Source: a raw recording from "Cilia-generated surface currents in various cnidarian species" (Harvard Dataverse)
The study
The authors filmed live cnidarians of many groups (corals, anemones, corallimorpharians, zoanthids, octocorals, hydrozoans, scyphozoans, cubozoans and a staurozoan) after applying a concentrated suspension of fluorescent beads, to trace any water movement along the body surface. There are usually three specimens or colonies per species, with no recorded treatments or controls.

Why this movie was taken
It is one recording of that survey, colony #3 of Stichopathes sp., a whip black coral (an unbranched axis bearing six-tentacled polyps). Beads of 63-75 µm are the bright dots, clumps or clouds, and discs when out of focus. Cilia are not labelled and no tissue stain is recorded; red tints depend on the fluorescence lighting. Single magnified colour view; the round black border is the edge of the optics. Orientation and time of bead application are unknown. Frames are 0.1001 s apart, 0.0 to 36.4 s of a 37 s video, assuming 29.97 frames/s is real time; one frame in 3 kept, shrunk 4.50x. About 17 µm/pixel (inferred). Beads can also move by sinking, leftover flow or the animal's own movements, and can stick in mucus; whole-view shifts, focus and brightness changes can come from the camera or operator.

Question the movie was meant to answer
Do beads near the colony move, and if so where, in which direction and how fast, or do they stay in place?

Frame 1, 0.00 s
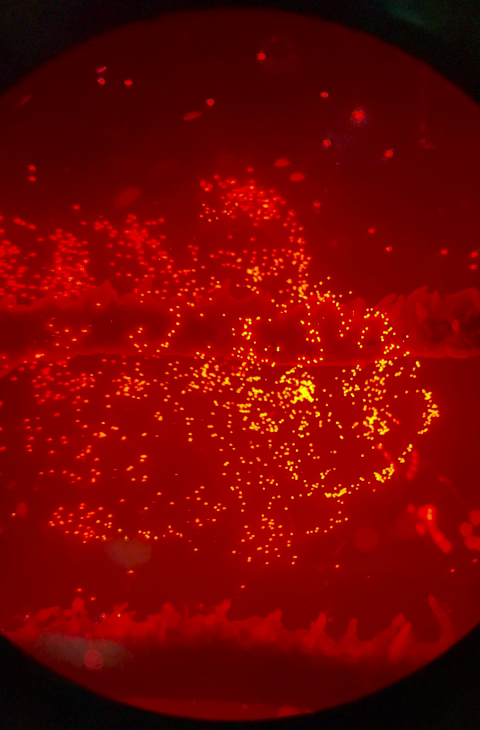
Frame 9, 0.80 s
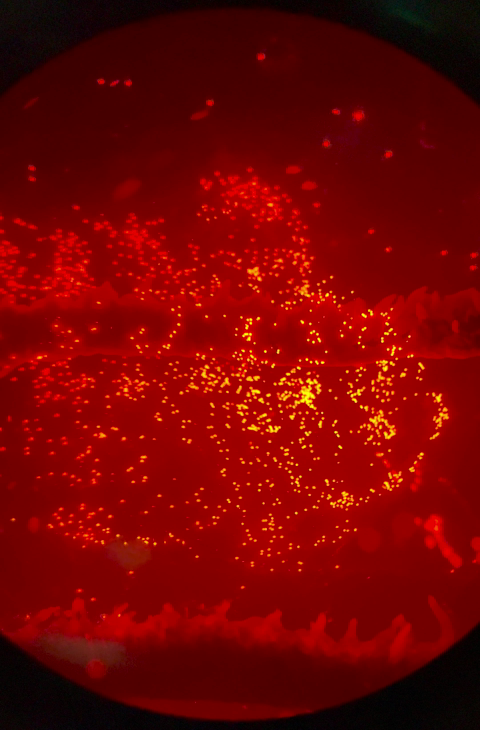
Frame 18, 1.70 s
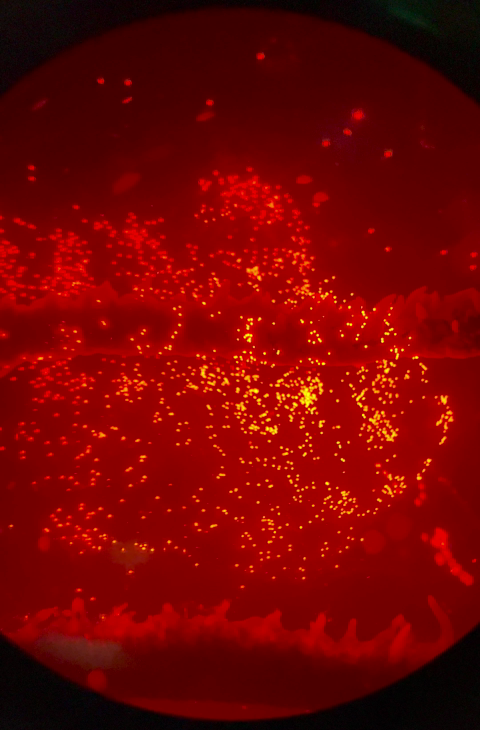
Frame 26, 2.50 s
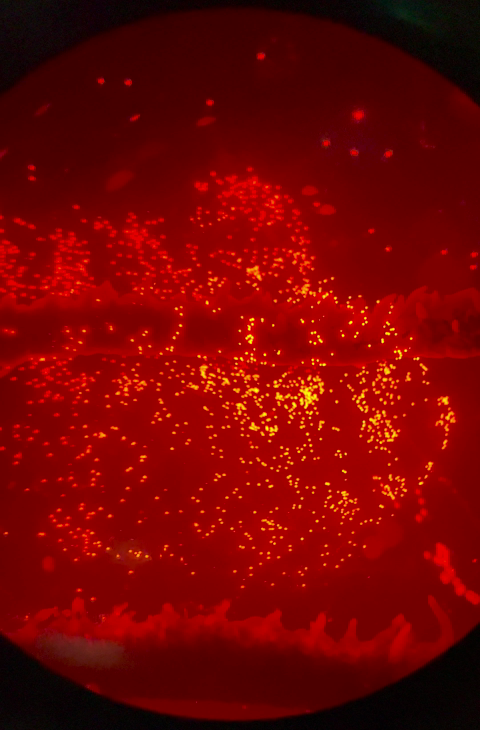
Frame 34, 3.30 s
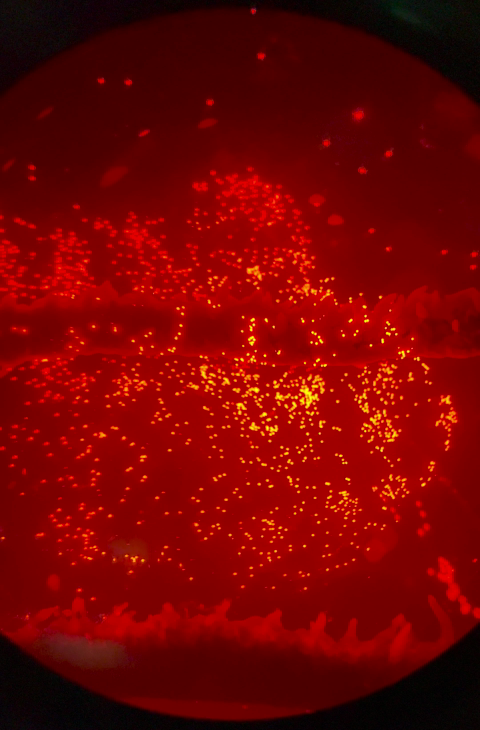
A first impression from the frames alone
The tissue clears itself of beads from the rear forward, at a slowing rate, while the patch beside it stays. Seen: beads cover the whole visible body at the start. By about 19.5 s roughly the rear two-thirds is nearly bare, and the rear edge of the bead population has shifted forward along the whip. The neighbouring patch keeps its layout. The counts in the notes (nearly 120, 70, 47 and 24 at 0, 8.5, 15.8 and 36.4 s) imply a loss of about 6% per second at first and about 3% per second later, which suggests a mobile fraction plus a retained one. Inference: epidermal cilia probably carry beads one way along the whip, and this would work as sediment shedding. One-way transport with almost no resupply could by itself give this order of emptying.

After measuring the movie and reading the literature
Whip black coral sheds most beads in 36 seconds
On one living whip coral colony about 90 of 103 beads left the visible stem in 36 seconds by sliding along it and off both its sides, which fits the along-stem surface current the authors already report, but drifting water could also have helped push them.

What cannot be tested comes first: no dead or cilia-arrested whip was filmed, and free beads drift the same general way as beads on the tissue, so the cause of the movement is not isolated.

What is seen is plain. In this movie sharp beads on the visible stem fall from 103 to 12 in 36 s, and the left part is bare by 24 s. Twelve detection settings over the same stretch agree within 10 to 16 beads left. It is transport, not fading: 112 of 115 moving track pieces go right, and brightness holds until a margin is reached. Counts are of visible beads; some may sit out of sight under the margin or in the tentacle fringe, and image shrinkage merges touching beads.

Three parts of the first reading change. The loss does not slow to 3% per second: it is 8.4% per second for five seconds, then 5 to 7%. The curve does not need a retained fraction, but one of up to about 10% is not excluded, and five beads near the right end hardly move. Emptying is not only rear to front, since beads also spill over both long margins. The floor patch is a still reference only after about five seconds.

Of three sister movies, colony 2 repeats the clearing (about 107 to 3 beads; 80 of 87 moving tracks to the same side), one colony 1 take clears briefly and is resupplied (7 of 33 moving tracks go the opposite way), and the other gains beads. Clearing is thus not general; it depends on supply.

Cilia remain the likeliest driver, at about 60%. Beating epidermal cilia and tipward flow are documented in this genus (PMC13319206), beads share scalloped lanes, they stall and speed up at similar places at different times, and some go up against the drift. Against this, free beads move right and down in both colonies; that drift rises from 34 to 265 µm/s in the main movie, so the rising speed on the stem proves nothing; and in colony 2 on-body speed drops to zero at 20-30 s (8 tracks). Sinking off a rounded stem may explain part of the sideways loss.

The nearest paper, the source PMC13111671, already reports along-stalk currents in Stichopathes and names clearing of the surface as a stopping point. What is left is a loss rate from two colonies, with its cause open. Sediment shedding is inference.

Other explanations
1. Leftover or persisting water drift pushes beads along (25% as main driver; likely contributes). For: same general direction as free beads (median 134, 170 µm/s right, down; colony 2: 138, 203), and it does not die away in the main movie. Against: beads going up at the upper margin, opposite to the drift; a large defocused clump crossing leftward at about 380 µm/s in 25-35 s, so the water is not one stream. Drift depth above the tissue is unknown.
2. Sinking and rolling off a rounded stem (15% as main driver; likely adds to sideways loss). For: beads are 1.09 g/cm3, losses go to both sides. Against: it does not give long axial travel. The Methods say near-neutral buoyancy was set.
3. Focus loss in place: under 2%.
4. Two kinetic classes, mobile plus retained: not needed by the curve, but a retained 10% is not excluded, and five near-still beads are seen.

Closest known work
PMC13111671 (opened, passages), the nearest: same species, dataset and bead method; along-stalk currents reported and clearing mentioned as a stopping point. Left as new: only a bead-loss curve. PMC13319206 (opened, passages): Stichopathes sp. with beating cilia and strong upward flow on the polyp-free side carrying particles to the tips; outward transport suggested for waste; no clearance curve in the passages read. PMC5457416 and PMC4740404 (search abstracts only, not opened): sediment clearing by a sponge; mucus and particle removal in the coral Lophelia.

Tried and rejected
Persisting on-body speed as proof of cilia: withdrawn, because free drift also persists and rises. The claim that the curve shows no retained class: narrowed; bootstrap limits reach +11 beads, and most fits cut at x<340 give a negative plateau, as does the refit from 6 s (-11). Excerpting: decoding kept one frame in 3 and shrank the image 4.5x, which merges touching beads, so counts are lower limits when dense; beads under the lower margin or in the tentacle fringe are out of sight, so leaving the view is not leaving the animal. First count that included beads beyond the lower edge (216 to 132) was replaced by an edge-limited mask. Tip identity is not visible; 'right' is used.

